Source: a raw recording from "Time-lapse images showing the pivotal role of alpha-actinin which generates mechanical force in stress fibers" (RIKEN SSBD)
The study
The authors use shRNA to knock down all four isoforms of the actin crosslinker alpha-actinin in mouse C2C12 myoblasts and compare them with non-targeting shRNA controls. The archive holds confocal movies of stress fibers, FRAP of GFP-actin and 4-hour migration movies.

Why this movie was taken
It is one of several recordings in a single-cell migration assay comparing knockdown and control cells on fibronectin-coated glass or soft polyacrylamide gel. This one is the knockdown (not a knockout) on 2.3 kPa gel, seeded sparsely and grown overnight. Single panel, phase contrast in grey, no fluorescence, so actin and alpha-actinin are not visible. Nikon BioStation IM, 37 C, 5% CO2; 25 frames, 10 min apart, 0 to 240 min; 0.441 µm per pixel, field 353 x 265 µm. No stimulus or drug is recorded. Seven focal planes 2 µm apart were taken; the single sharpest plane overall is shown throughout. Contrast is fixed, so bright halos can clip; drift and background are uncorrected. Whole-field brightness changes are probably instrumental, and stationary blurred rings or shading probably out-of-focus material or optics (both inferred). There is no control in this file.

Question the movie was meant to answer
How do alpha-actinin knockdown cells on a soft gel behave over 4 hours, in shape and in position?

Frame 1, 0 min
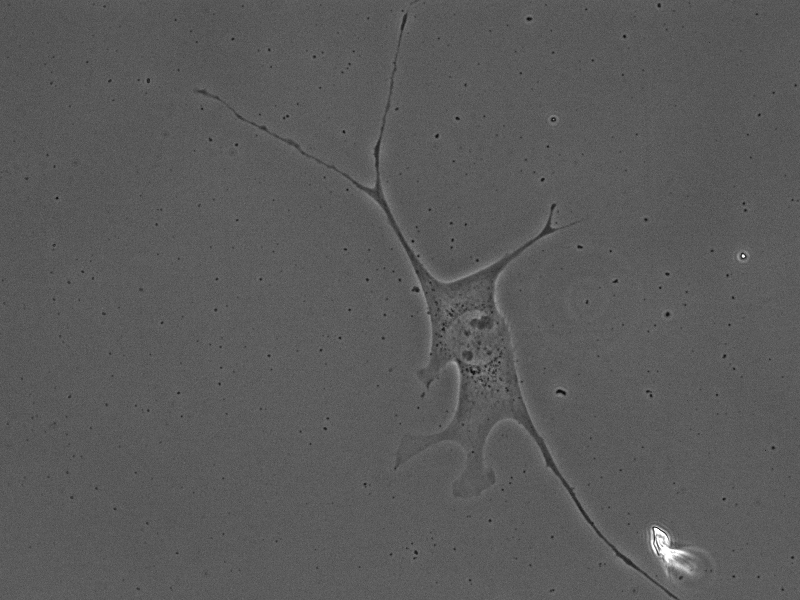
This is a single mouse C2C12 myoblast, depleted of the actin crosslinker alpha-actinin and sitting alone on a soft gel. A crawling myoblast normally pushes its membrane out by actin polymerisation and grips fibronectin through integrin adhesions. Myosin II then pulls on actin bundles to bring the body forward and free the rear. Alpha-actinin ties those bundles together and helps link them to adhesions, so the experiment asks how shape and movement fare over 4 hours when it is scarce and the substrate yields.

At the start the cell is interphase and looks healthy, with an intact nucleus, dark nucleoli, and granules, probably lysosomes, lipid droplets or other vesicles, clustered around it. It is strongly branched: a small body sends out thin processes, one of them forked, spanning at least 300 µm, because the longest one runs out of the field. Smooth inward-curving edges between the arms suggest membrane and cortex under tension between a few anchored points, so some contractility probably persists. At the end opposite the forked process, thin, flat lobes fan out and are the likeliest protrusive sites, while the slender processes could be retraction tails or exploratory extensions. One frame cannot show which end leads, and without a control the branching cannot be credited to the knockdown.

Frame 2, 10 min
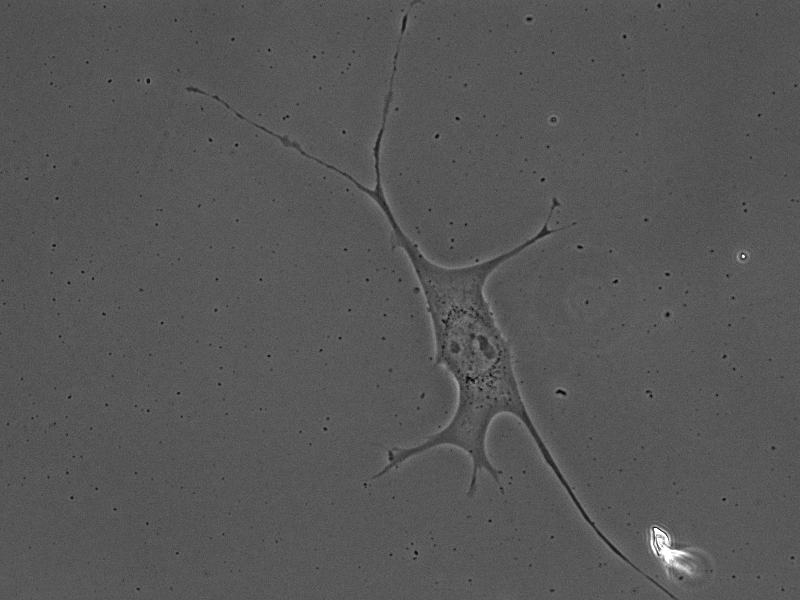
The myoblast is remodelling its edge quickly while its outer anchor points largely hold. The broad, thin lobes opposite the forked process have collapsed into narrow, forked spikes, and the small projection beside the nucleus has withdrawn. The spikes still reach about as far as the lobes did, and one reaches roughly 10 µm farther, so this is not simple retraction. Probably Arp2/3-driven sheets lost support and contracted between a few adhesions, perhaps after a brief advance between frames. I called these lobes the likeliest protrusive sites, but they are evidently short-lived.

At the other end, the edge spanning the two arms has moved outward by about 6 µm, and a small flap has appeared on the forked process's stem. Cytoplasm may be shifting that way, but the nucleus has barely moved, so direction remains open. The nucleus appears to have turned: its two main nucleoli now lie side by side. Microtubule motors or actin forces could turn it; lost alpha-actinin cannot be singled out.

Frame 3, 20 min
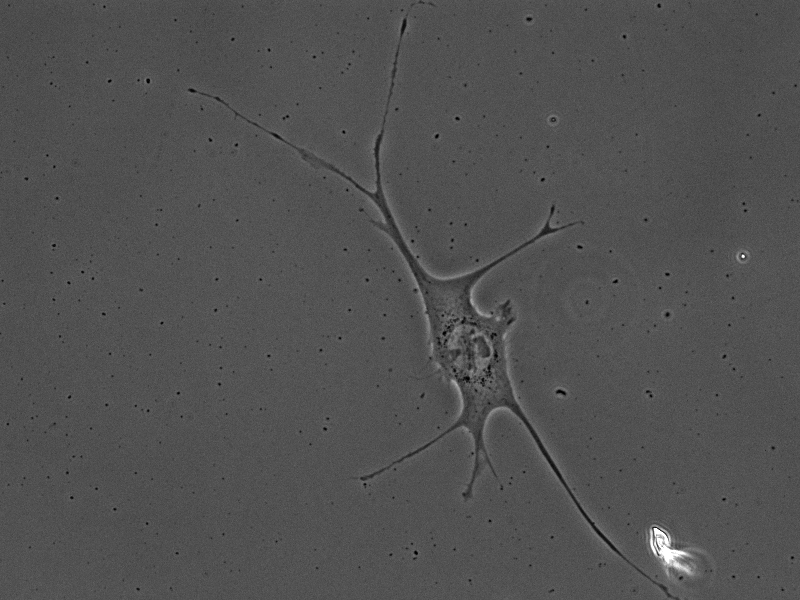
The myoblast is pulling the membrane between its arms inward while opening a new protrusion beside the nucleus, so its activity is scattered rather than focused into one front. The edge spanning the two upper arms has fallen back about 5 µm, cancelling the last interval's advance; that was a fluctuation, not a cytoplasmic shift setting direction. At the opposite end, the web has narrowed into thin arms, yet the outer tip has crept about 5 µm farther, so adhesion persists there.

The new flank protrusion is dark, ragged and several micrometres long, probably an Arp2/3-driven ruffle partly lifted off the gel. Across the body, fine threads have appeared, either filopodia or retraction fibres. On the forked process's stem, the small flap has given way to a pointed one roughly 11 µm nearer the fork, so that protrusion has travelled or been replaced.

The nucleus looks narrower, with lengthwise dark strands between paler patches. Its two main nucleoli are still present. The strands could be envelope folds from sideways squeezing or slackened tension, or chromatin beginning to condense, and a slight focus change could contribute. Its centre has barely moved.

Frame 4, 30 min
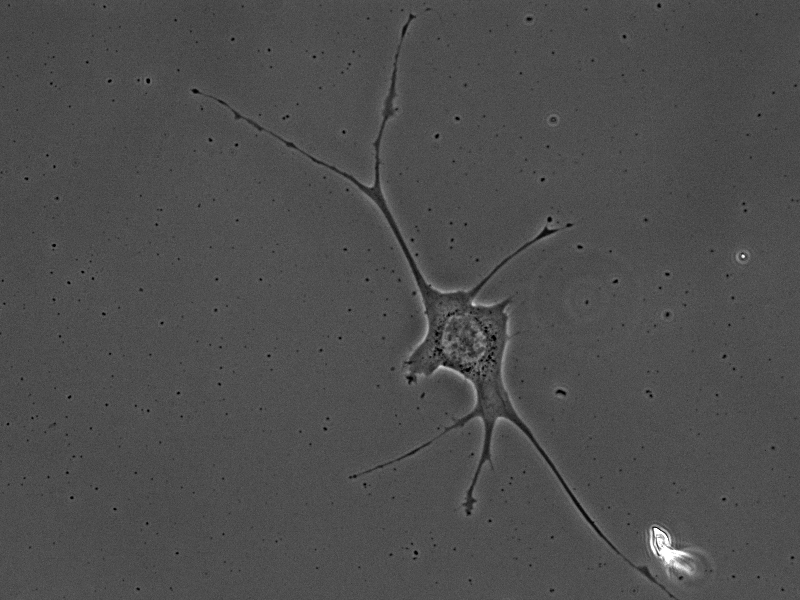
The myoblast is probably entering mitosis while its edge keeps remodelling. In the nucleus, the two large nucleoli seen at 20 min are gone, and a coarse mottle fills a rounder outline that is still distinct. Nucleoli dissolve and chromatin condenses in prophase, so this is the likeliest reading, and the dark strands at 20 min may have been its beginning. DNA is unlabelled, so condensation is inferred.

Protrusion has shifted toward the body, with no single front. Where the fine threads stood at 20 min, a lobe has grown about 12 µm with a dark, ragged tip, probably an actin-driven ruffle. This favours those threads having been exploratory filopodia rather than retraction fibres. On the opposite flank, the ruffle has broadened into a flat corner ending in a spike. The edge between the upper arms has retreated another 6 µm or so, and the shorter arm's branches and the stem flap have withdrawn. Meanwhile the middle lower process has lengthened about 7 µm.

The nucleus has moved about 5 µm toward the forked process, probably pulled or pushed by rebalanced actomyosin or microtubule forces; with that edge retreating, this is not yet migration.

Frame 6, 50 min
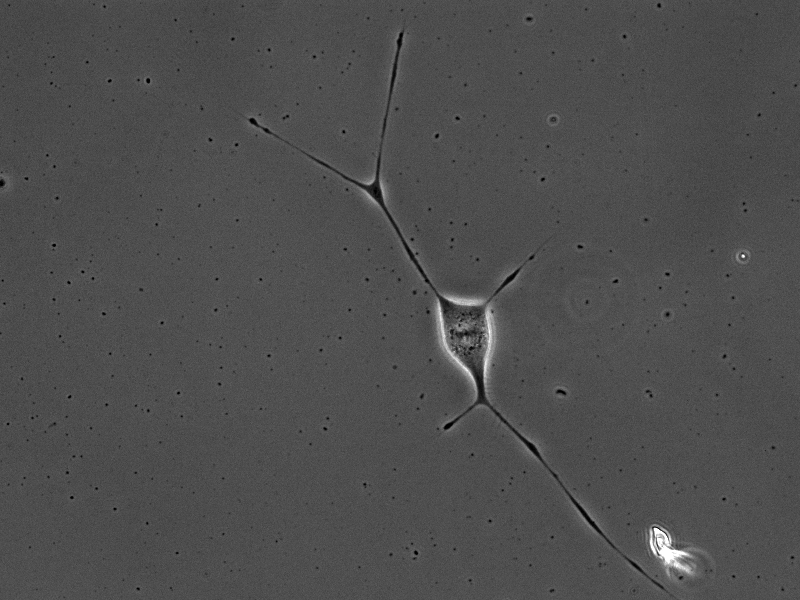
The myoblast has most likely reached metaphase, so this contraction looks like mitotic rounding rather than a migration step. At 30 min it still had a broad, flat body and a distinct nucleus, though without nucleoli. By 40 min both flank protrusions were gone and the nuclear outline was lost. Short dark rods, probably condensed chromosomes in prometaphase, then lay lengthwise beside a pale centre. Now a dark bar about 11 µm long lies across the cell with paler zones on either side, as expected for a metaphase plate and granule-excluding spindle. DNA is unlabelled, so this remains an inference.

In other cells, Cdk1 dismantles adhesions, partly by having the integrin activator kindlin degraded [PMC9106588], while RhoA and myosin II stiffen the cortex. Consistent with that, the body has narrowed to about 20 µm and its halo has brightened, showing thickening. The middle lower process has withdrawn, one fork arm has shortened by almost 30 µm, and swellings suggest cytoplasm draining from the processes. Long tethers still prevent a spherical shape; whether alpha-actinin loss contributes is unknown. The flank corner seen at 30 min was transient.

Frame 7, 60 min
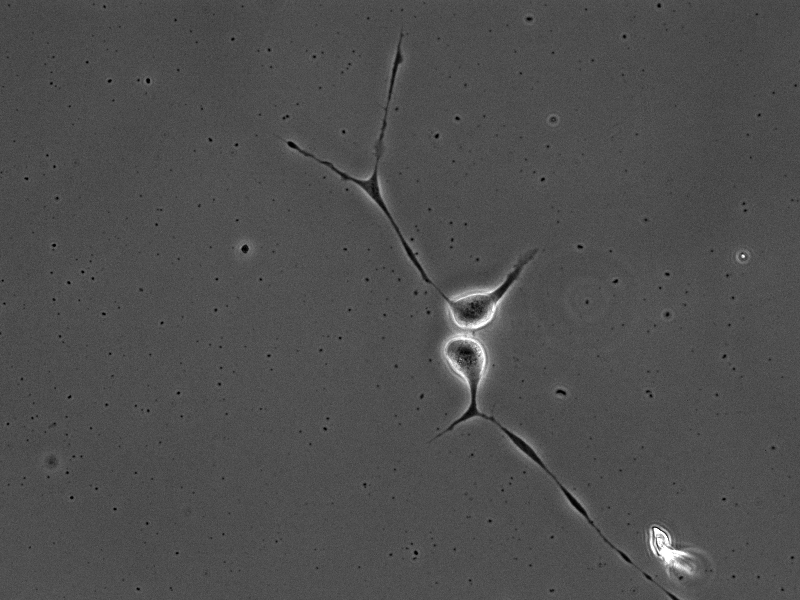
The myoblast has divided: between frames it went through anaphase and its furrow closed almost completely, leaving two rounded daughters about 20 µm apart. The cleft cuts where the dark bar lay, parallel to it, strongly supporting that bar as the metaphase plate. The spindle probably directed RhoA to the equator, where an actomyosin ring constricted. A thin midbody bridge may remain, but the halos hide it, so final separation is unproven.

In other cells, alpha-actinin depletion speeds furrowing. Completion within 10 min shows that its reduction did not block cleavage here, but cannot show acceleration without a control.

The daughters inherit the mother's processes: one keeps the forked process and short arm, the other the opposite branches. One fork arm has retracted another 20 µm or so and looks kinked, suggesting lost tension. Meanwhile the short arm has thickened with a ragged tip, and the lower side process has lengthened, probably early respreading along retained attachments.

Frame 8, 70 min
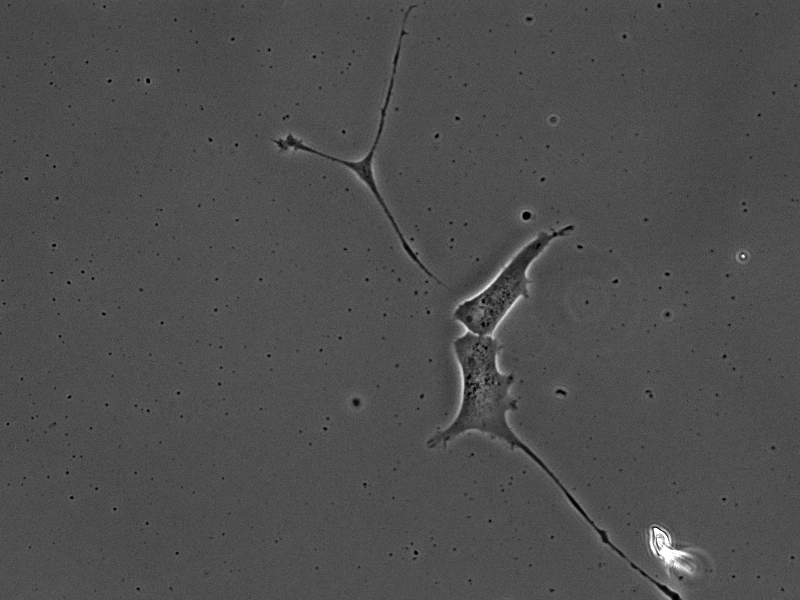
The daughters have flattened and respread within 10 minutes, showing rapid mitotic exit. In other cells, falling Cdk1 activity lets integrin adhesions rebuild and Rac-driven actin protrusion resume. Here the bright halos have thinned and granular cytoplasm has filled the inherited arms. The upper daughter extends about 18 µm farther along its short arm, while the lower one spreads between its branches and puts out small ruffles on one flank. This supports retained processes acting as spreading tracks, and the alpha-actinin knockdown did not prevent it. The daughters still meet at a narrow waist that could hide the midbody, so abscission remains unresolved.

The forked process has nearly or completely lost its link to the upper daughter, its base fading into a barely visible thread. Its fork has shifted roughly 9 µm outward, consistent with released pull from the body. Yet one tip has widened into a ragged ruffle and the other arm has lengthened by about 11 µm, so it keeps active actin machinery even if it is becoming a fragment without a nucleus.

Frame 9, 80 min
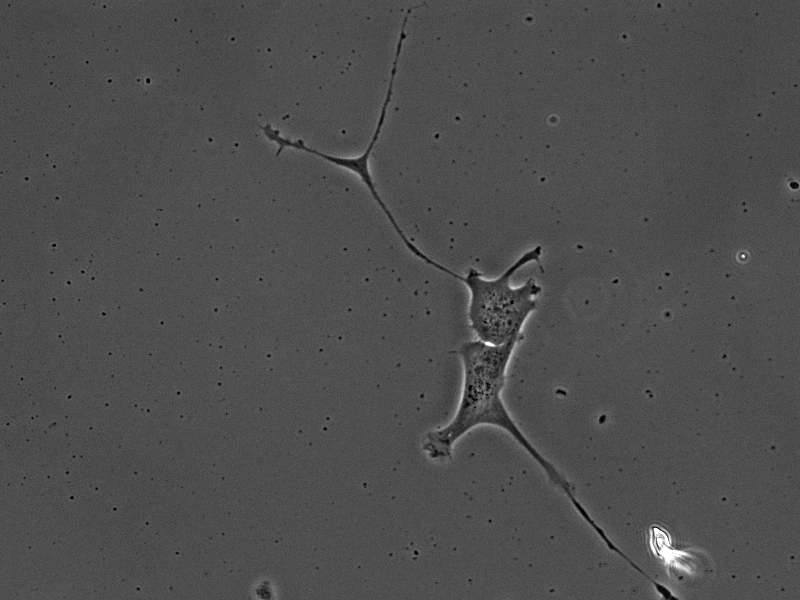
The upper daughter is switching its spreading axis. Its short arm has pulled back about 18 µm, cancelling the last advance, while its body has broadened and sends a ruffled corner toward the forked process and a second ruffled lobe from the opposite flank. Nascent adhesions on the arm probably failed under renewed actomyosin pull, as Rac-driven protrusion restarted elsewhere.

The forked process now runs continuously, and thicker, into that new corner, so my suggestion that it was becoming a detached fragment looks wrong. The thin thread probably survived as a tether and refilled with cytoplasm; refusion or mere contact is less likely, though not excluded. One fork tip has crept about 8 µm farther.

The lower daughter has lost its flank ruffles, but its side process now ends in a broad, folded ruffle, so protrusion is concentrating at the arm end. The sisters touch along a wider front with a bright gap in part of it, and overlap could still conceal the midbody. Alpha-actinin depletion leaves protrusion active here, but lasting direction has not emerged.

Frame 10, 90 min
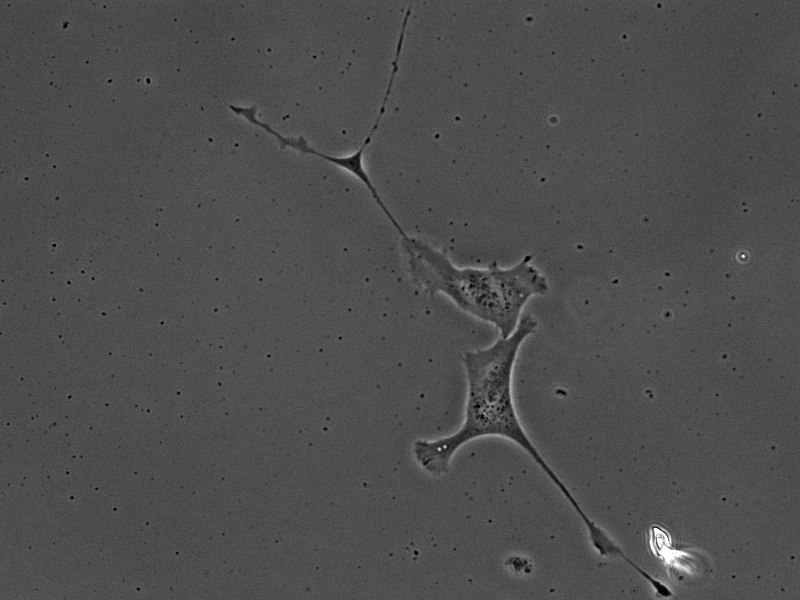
The upper daughter is polarising, pushing a broad, thin lamella about 34 µm along the base of the forked process. Its feathery edge suggests Rac- and Arp2/3-driven actin growth, with the inherited process probably acting as a track. The short arm has been absorbed into a ruffled opposite corner, and the granular cell body has followed the lamella by roughly 10 µm. This is the first coordinated protrusion and body movement, though one interval does not establish lasting migration.

The sisters are pulling apart, their wide front reduced to a pointed contact where a midbody could persist. The lower daughter keeps its body in place and sends a lobe past that contact. Its folded side ruffle has flattened into a fan holding two bright vesicles, possibly macropinosomes. An oval with dark nucleolus-like bodies suggests nuclear reassembly.

In its long process, a swelling sits about 29 µm farther outward, probably a travelling actin-rich or cytoplasmic bulge. One fork tip has advanced about 17 µm, so distal protrusion also remains active despite the knockdown.

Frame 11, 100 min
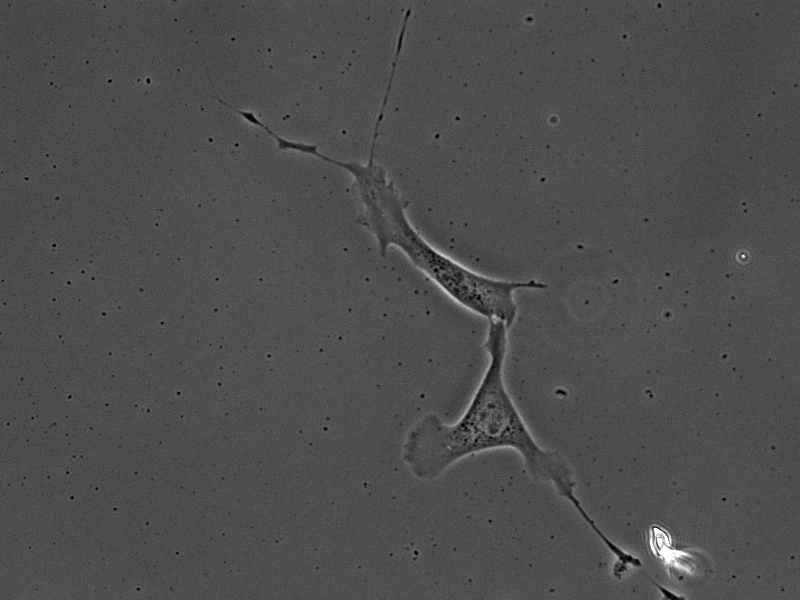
The daughters are now moving in opposite directions. The upper daughter's lamella has advanced another 36 µm or so and reached the fork, supporting the idea that the inherited process guides it. Its granular body has followed by about 15 µm and narrowed, while the ruffled rear corner has collapsed into a spike still anchored near its old tip. That is a front-and-rear layout, probably Rac-driven actin growth ahead and myosin II contraction behind. Two intervals of coordinated advance make this convincing early migration, despite the knockdown.

The lower daughter's nucleus, now clearer with two nucleolus-like bodies, has moved about 16 µm away from its sister. Its side fan has broadened into a smooth lamella and a second has opened at the base of its long process, so protrusion remains split. Its end nearest the sister has been drawn into a neck, suggesting tension from opposing pulls. Bright spots mark the contact but cannot establish a midbody or abscission.

The long process's swelling sits about 14 µm farther out, and beyond it the process thins to a barely visible thread, so its far end is still attached rather than shed. A granular clump that was drifting free at 90 min has lodged against the swelling; it is not part of the cell.

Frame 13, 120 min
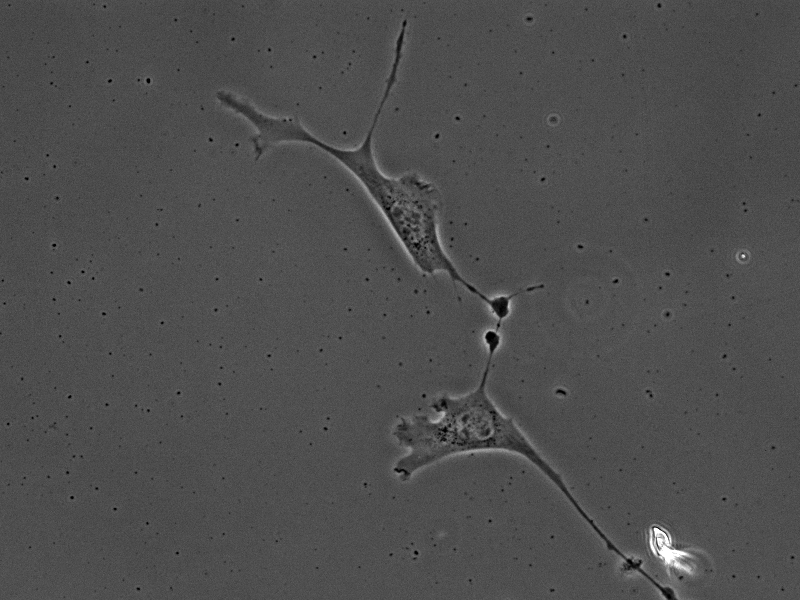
The sisters are crawling apart, and the pull has stretched their contact into what is probably the midbody bridge. The contact narrowed to a dark knob by 110 min, and now two phase-dense bulbs, probably cytoplasm trapped in the rounding tails, sit about 15 µm apart on a thread with a tiny central bead. The bead could be the midbody's dense core. A visible link an hour after cleavage suggests that abscission is incomplete, though a simple membrane tether would look similar.

The upper daughter sustains its migration: its body has moved about 32 µm in 20 minutes. Its lamella first fanned across the fork, then collapsed there as one arm filled almost to its tip. Rac-driven protrusion probably selected that adhesive track while myosin II drew up the rear, although a new flank ruffle shows that side protrusion persists.

The lower daughter's nucleus shifted only about 10 µm, and its smooth side lamella broke into folded ruffles. Its long process has thickened again where it had thinned to a thread at 100 min, so cytoplasm still passes along it to its far end.

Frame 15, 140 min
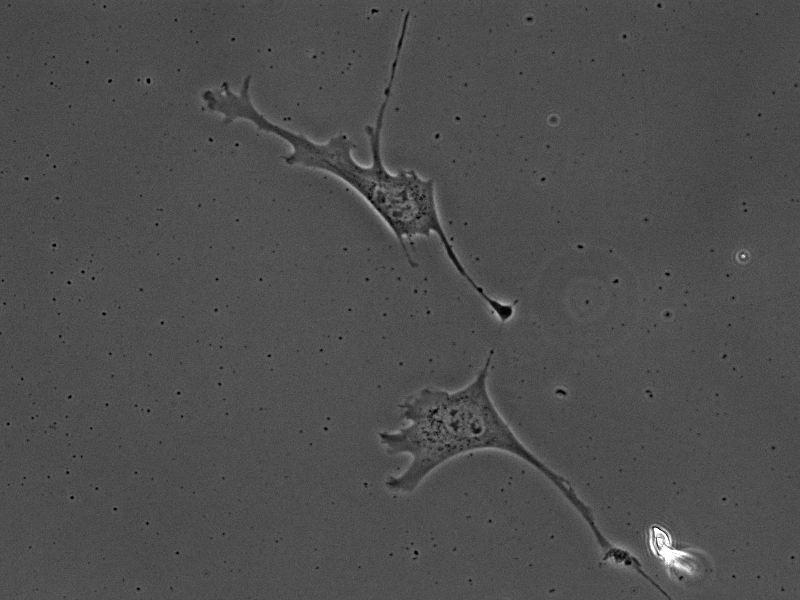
The sisters have probably completed separation: the thread between them was still visible at 130 min, but about 14 µm now separates their tips. That is roughly 80 min after cleavage, so alpha-actinin knockdown did not prevent it. The lower bulb emptied into its tail first, and a small bead then stayed on that tip, possibly the midbody remnant. ESCRT-III cutting beside the midbody or simple tearing would look alike, and a thread too thin to see could persist. The upper knob barely recoiled, so it is probably still anchored to the gel.

The upper daughter has slowed, its body moving only about 8 µm in 20 minutes. Its leading arm split into lobes as new protrusions opened near the fork, while the long rear tail probably resists advance.

The lower daughter has flattened and widened with little nuclear movement, pushing out several side lobes. Its long process has broadened and put out small flaps along its length, so it is still protrusive rather than a passive tail. The debris clump lodged on it sits about 7 µm nearer the cell, which could reflect inward flow of the process surface but is not evidence that the process itself has shortened.

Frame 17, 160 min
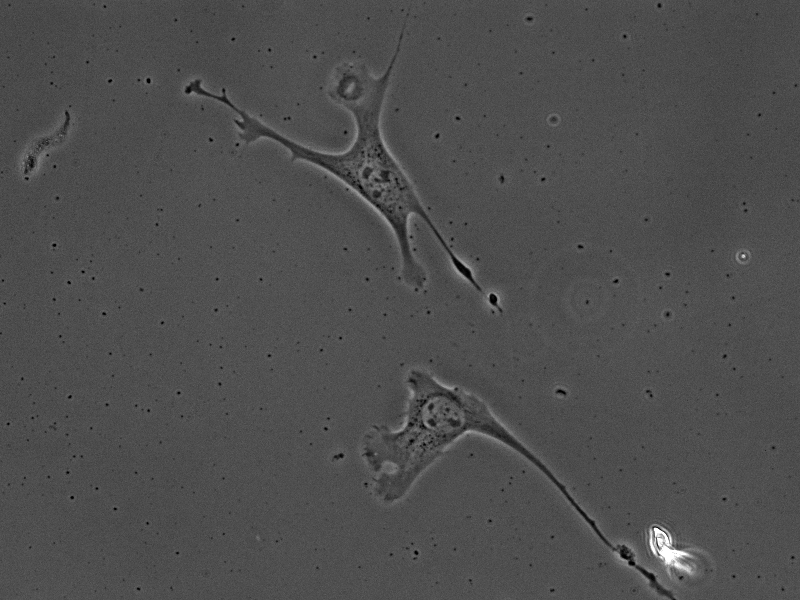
The sisters are no longer under shared tension, and each is reorganising its own front and rear, which strengthens the case for completed abscission. The lower daughter has fully absorbed its sister-facing tail. A dark bead sits on its rim at 150 and 160 min, near where that tail was, and is probably the one that rode the tail tip at 140 min, so a midbody remnant may have stayed with this daughter. The upper daughter's knob held at 150 min, then shrank to a bead while a swelling appeared about 25 µm up the tail. Its anchorage is probably failing, with cytoplasm draining inward; whether the bead is tethered or shed is unclear.

The upper daughter's body has advanced about 14 µm, but its front has split. Its leading arm thinned as a broad protrusion filled the other inherited track, ending in a ring-like fold, perhaps a circular dorsal ruffle. A rear spike also became a flat foot.

The lower daughter's nucleus has moved about 12 µm away from its long process, while a ruffled fan widens on the opposite side. That process is probably becoming its tail, though one interval cannot establish this.

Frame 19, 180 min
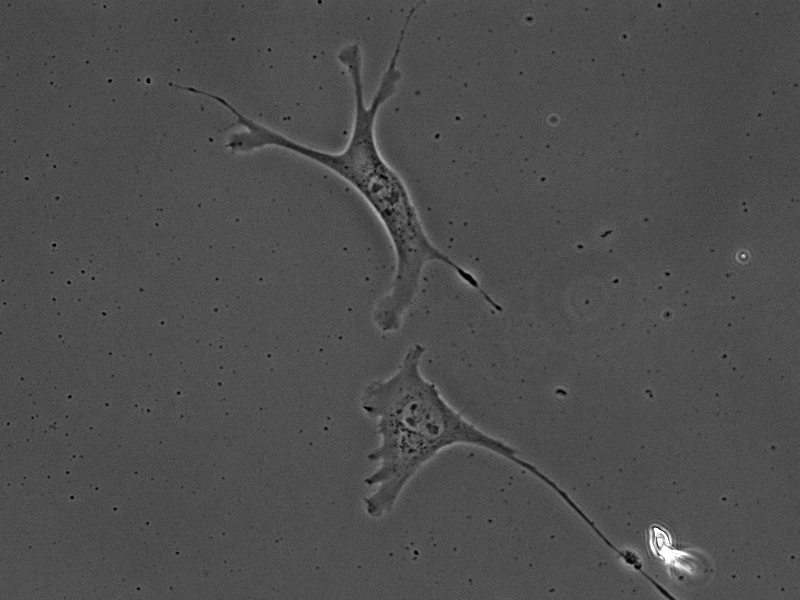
The upper daughter is losing its front-rear polarity, and its former rear foot is becoming a second front. That foot has advanced about 20 µm back toward the sister, steadily over both intervals. It widened as granular cytoplasm filled the web beside the tail, and the nucleus slipped back about 9 µm with it. The ring-folded protrusion collapsed to a spike by 170 min, then regrew as a thin stalk with a small foot. Probably the remaining arms compete for Rac-driven actin growth; whether alpha-actinin loss weakens polarity needs a control.

The old tail's tip has not moved and is continuous again, so I was wrong to suggest its anchorage was failing. The bead there probably refilled or merged with the tail.

The lower daughter's nucleus has moved another 10 µm or so away from its long process, strengthening that process's role as tail. Yet its front margin broke into ruffled lobes without net advance, so the body is catching up. Another lobe points toward the sister, and the gap between them has shrunk from about 36 to 15 µm; attraction cannot be inferred.

